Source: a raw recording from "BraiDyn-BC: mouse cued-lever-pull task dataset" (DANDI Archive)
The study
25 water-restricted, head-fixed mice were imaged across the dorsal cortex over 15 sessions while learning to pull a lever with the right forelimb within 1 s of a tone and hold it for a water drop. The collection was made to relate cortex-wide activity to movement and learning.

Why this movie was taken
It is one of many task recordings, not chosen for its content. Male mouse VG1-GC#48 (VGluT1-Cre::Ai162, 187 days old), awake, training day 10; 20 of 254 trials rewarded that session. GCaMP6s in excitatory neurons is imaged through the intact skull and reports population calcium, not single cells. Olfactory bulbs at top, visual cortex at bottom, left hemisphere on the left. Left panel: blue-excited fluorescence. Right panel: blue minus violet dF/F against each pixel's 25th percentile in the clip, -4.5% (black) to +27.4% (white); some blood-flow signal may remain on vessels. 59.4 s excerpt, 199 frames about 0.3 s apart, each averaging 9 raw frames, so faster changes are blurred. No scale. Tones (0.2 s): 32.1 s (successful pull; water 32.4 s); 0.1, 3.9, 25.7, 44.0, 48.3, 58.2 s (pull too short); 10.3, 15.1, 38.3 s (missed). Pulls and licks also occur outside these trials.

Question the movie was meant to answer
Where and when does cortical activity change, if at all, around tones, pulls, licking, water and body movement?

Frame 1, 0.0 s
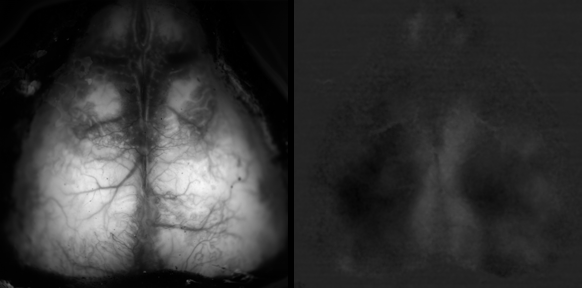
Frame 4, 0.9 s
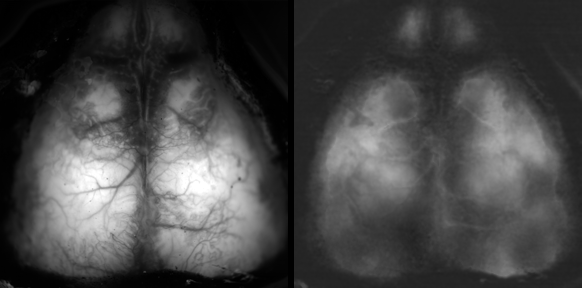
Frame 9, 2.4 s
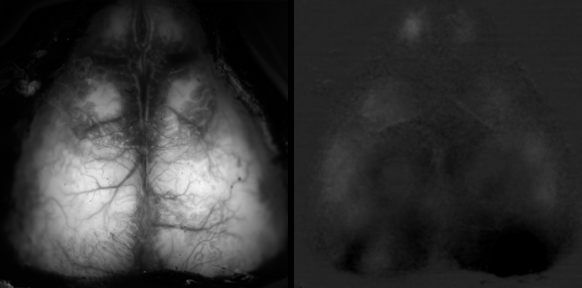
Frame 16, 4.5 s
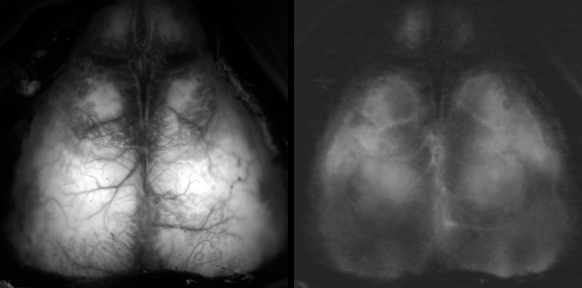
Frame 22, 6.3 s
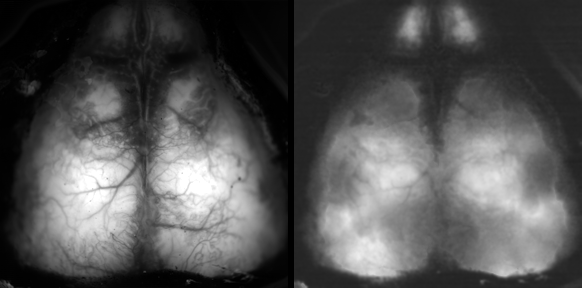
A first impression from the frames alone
Lick or lever contact follows most tones within about 0.1 to 0.3 s, so the tone may trigger a fast stereotyped reaction. From the behavioural times in the notes: contact begins at 0.3 s (tone 0.1), 4.0 (3.9), 10.5 (10.3, scored a miss), 25.9 (25.7), 32.2 to 32.3 (32.1), 44.1 (44.0), 48.5 (48.3) and 58.3 to 58.4 (58.2). Licking was already continuous at 15.1 s, and only 38.3 s lacks a prompt contact. The long 25.7 s pull began later, at 26.3 s. Inference: the tone looks effective in triggering mouth or limb movement even in failed trials, so some 'too short' pulls may be a fast orienting or startle-like twitch, or anticipatory movement, and not a failed learned hold. This qualifies the summary's emphasis on movement over tone: tone may drive movement, and movement may then drive most of cortex. Similar bouts without tones (18.0, 40.1, 52.6 s) show that the tone is not required.

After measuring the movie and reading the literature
Cue tone triggers licking, even in "missed" trials
In three mice in training, 20 of 22 cue tones were followed within about 0.3 s by the start of licking and 13 by a lever pull, and licking also followed 5 of 7 tones scored as missed; this is what mice first trained to lick would be expected to do, but whether it is learned could not be tested here.

Two tests that the interpretation needs could not be run: the same tone in untrained mice, and body video in the first 200 ms. Whether the response is learned is therefore inferred.

What is seen is clear. In three mice, one short clip each, 20 of 22 cue tones were followed within 0.35 s by the start of licking and 13 by a pull. In this clip it was 8 and 6 of 10 tones (the first reader counted nine). The task holds the tone back for 3-4 s after any pull, so a before/after comparison is unfair. Moments equally long after the last pull, but without a tone, predict about 0.8 licks and 1.9 pulls; each movie passes alone, and rounding of the times does not remove the effect. The times come from sensors, so image processing cannot have made them, but the excerpts hold only 22 of 452 trials and merge contacts into bouts.

The proposed startle-like twitch is the weaker part. These mice were earlier rewarded for licking the spout in a similar task, so a tone that releases licking is expected. Licks also followed five of seven tones scored as missed, though three of the five are from one mouse. Rewarded pulls began at 0.1-0.2 s in 7 of 7, short ones in 6 of 8; the other two were late, at 0.4 and 0.6 s. Not every failure is a fast reaction. A related task with licking-first training has a modal lever latency of about 160 ms. A conditioned lick, often with a pull, is the best explanation (about 75%). An unlearned twitch before it is not excluded, since pure tones evoke whisking at 67-100 ms.

Does the movement then drive the cortex? The cortex brightened at 17 of 19 evaluable prompted tones, above matched quiet moments when pooled, and did not ramp up beforehand (9 of 21 positive). Against this, the effect in this movie alone is only about one standard deviation above quiet moments, several self-initiated bouts gave similar rises, and the one contact-free tone fell on a declining baseline. At 0.3 s per frame, tone, movement and expectation cannot be ordered, so the causal chain is untested here. That sounds move mice and that the movement predicts visual-cortex activity is published.

The source paper reports rising cue response rates; I found no latency and no account of licks on misses. The nearest paper opened, PMC12370711, already has the licking-first training and the fast lever response. What is left is small: in these clips "missed" usually means no lever pull, not no response. It is most likely an ordinary learned response, worth knowing when trial labels are used.

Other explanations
1. Unlearned orienting or startle-like twitch as the main cause, about 12%. For: 200 ms pure tones trigger whisking and body twitches at 67-100 ms, from about 50 dB, and sounds can evoke startle-like movements in <50 ms; the cue is 70 dB, 10 kHz. Against: these are lick bouts, often about 1 s long, and licking is the pre-trained act. A small twitch before the lick is not excluded. Decisive test not available.
2. Anticipation of the next tone, about 5%. For: tones come at a fairly regular delay; the uncued pull at 52.6 s came 3.6 s after the previous one. Against: matched moments give about 0.8 lick and 1.9 pull hits of 22, and no cortical ramp precedes the tones.
3. Chance with a high background rate, <1%.
4. Trial gating alone, about 3%. It explains the absence of pulls before tones, not the burst after them; the Methods describe gating on pulls, not licks.
5. Electrical pickup on the lick line, about 3%. Against: many uncued pulls in the other two mice have no lick, 38.3 s has a tone but no lick, bouts outlast the 0.2 s tone. In the main mouse most uncued pulls do coincide with licks, so there this test is weak.

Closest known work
Nearest: PMC12370711 (opened): bimanual sound-cued lever task in head-fixed mice, first sessions rewarding licking within 1 s of the cue (78% success in the first). Same: cue, licking-first training, lever, modal lever latency about 160 ms. Differs: two levers, 85-90 dB, 100 ms tone; the passages read do not describe licks on missed lever trials. Left as new: only that 5 of 7 lever misses in these three clips contain a fast lick.
PMC12307678 (source, opened): cue response rate; no latency found.
PMC9905016 (opened): sounds evoke stereotyped body movements that predict sound-evoked V1 activity. Same idea of sound, movement, cortex; passive sounds, electrophysiology.
PMC13326863 (opened): pure tones trigger whisking at 67-100 ms without long-term habituation; whiskers, not licks or pulls.
PMC7332290 (opened): with a delay requirement, mice initially lick immediately after the cue, an unrewarded error; vibration, not tone.
PMC13738511 (only abstract text available): resting rotational phase predicts whether a cue leads to a lever pull; dataset not identifiable there.

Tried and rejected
Circular-shift null as the main test: rejected because tones are gated on lever quiet; replaced by a matched null.
The finding's own refutation test (contacts before as often as after): unfair for pulls.
Lick-lever cross-talk: argued against by uncued pulls without licks in the other two mice; not excluded in the main mouse.
My earlier wording that failed and rewarded pulls start equally fast: narrowed, as two of eight short pulls are late.
Tone-only cortical response: 15.1 and 38.3 s show none, but on falling baselines.
Single-trial cortical rises lie mostly within the 95% range of random times, so only the pooled value is used; matched pools are 5.7, 3.7 and 11.1 s.
Pre-tone cortical ramp (single cases at 48.3 and 58.2 s): not present on average.
Early midline brightening: also at the uncued bout of 40.1 s, outlining vessels (frame 135); not used.
Projection, averaging, excerpting: event times come from sensors, so the 9-frame averaging, baseline and display cannot create them. Rounding to 0.1 s was tested. Merging of contacts into bouts can hide short pulls or licks (and makes some 'too short' pulls look long). The 59.4 s excerpts cover 22 of 452 trials in the three sessions, so the rates may not hold for whole sessions. Averaging does blur the cortical order.

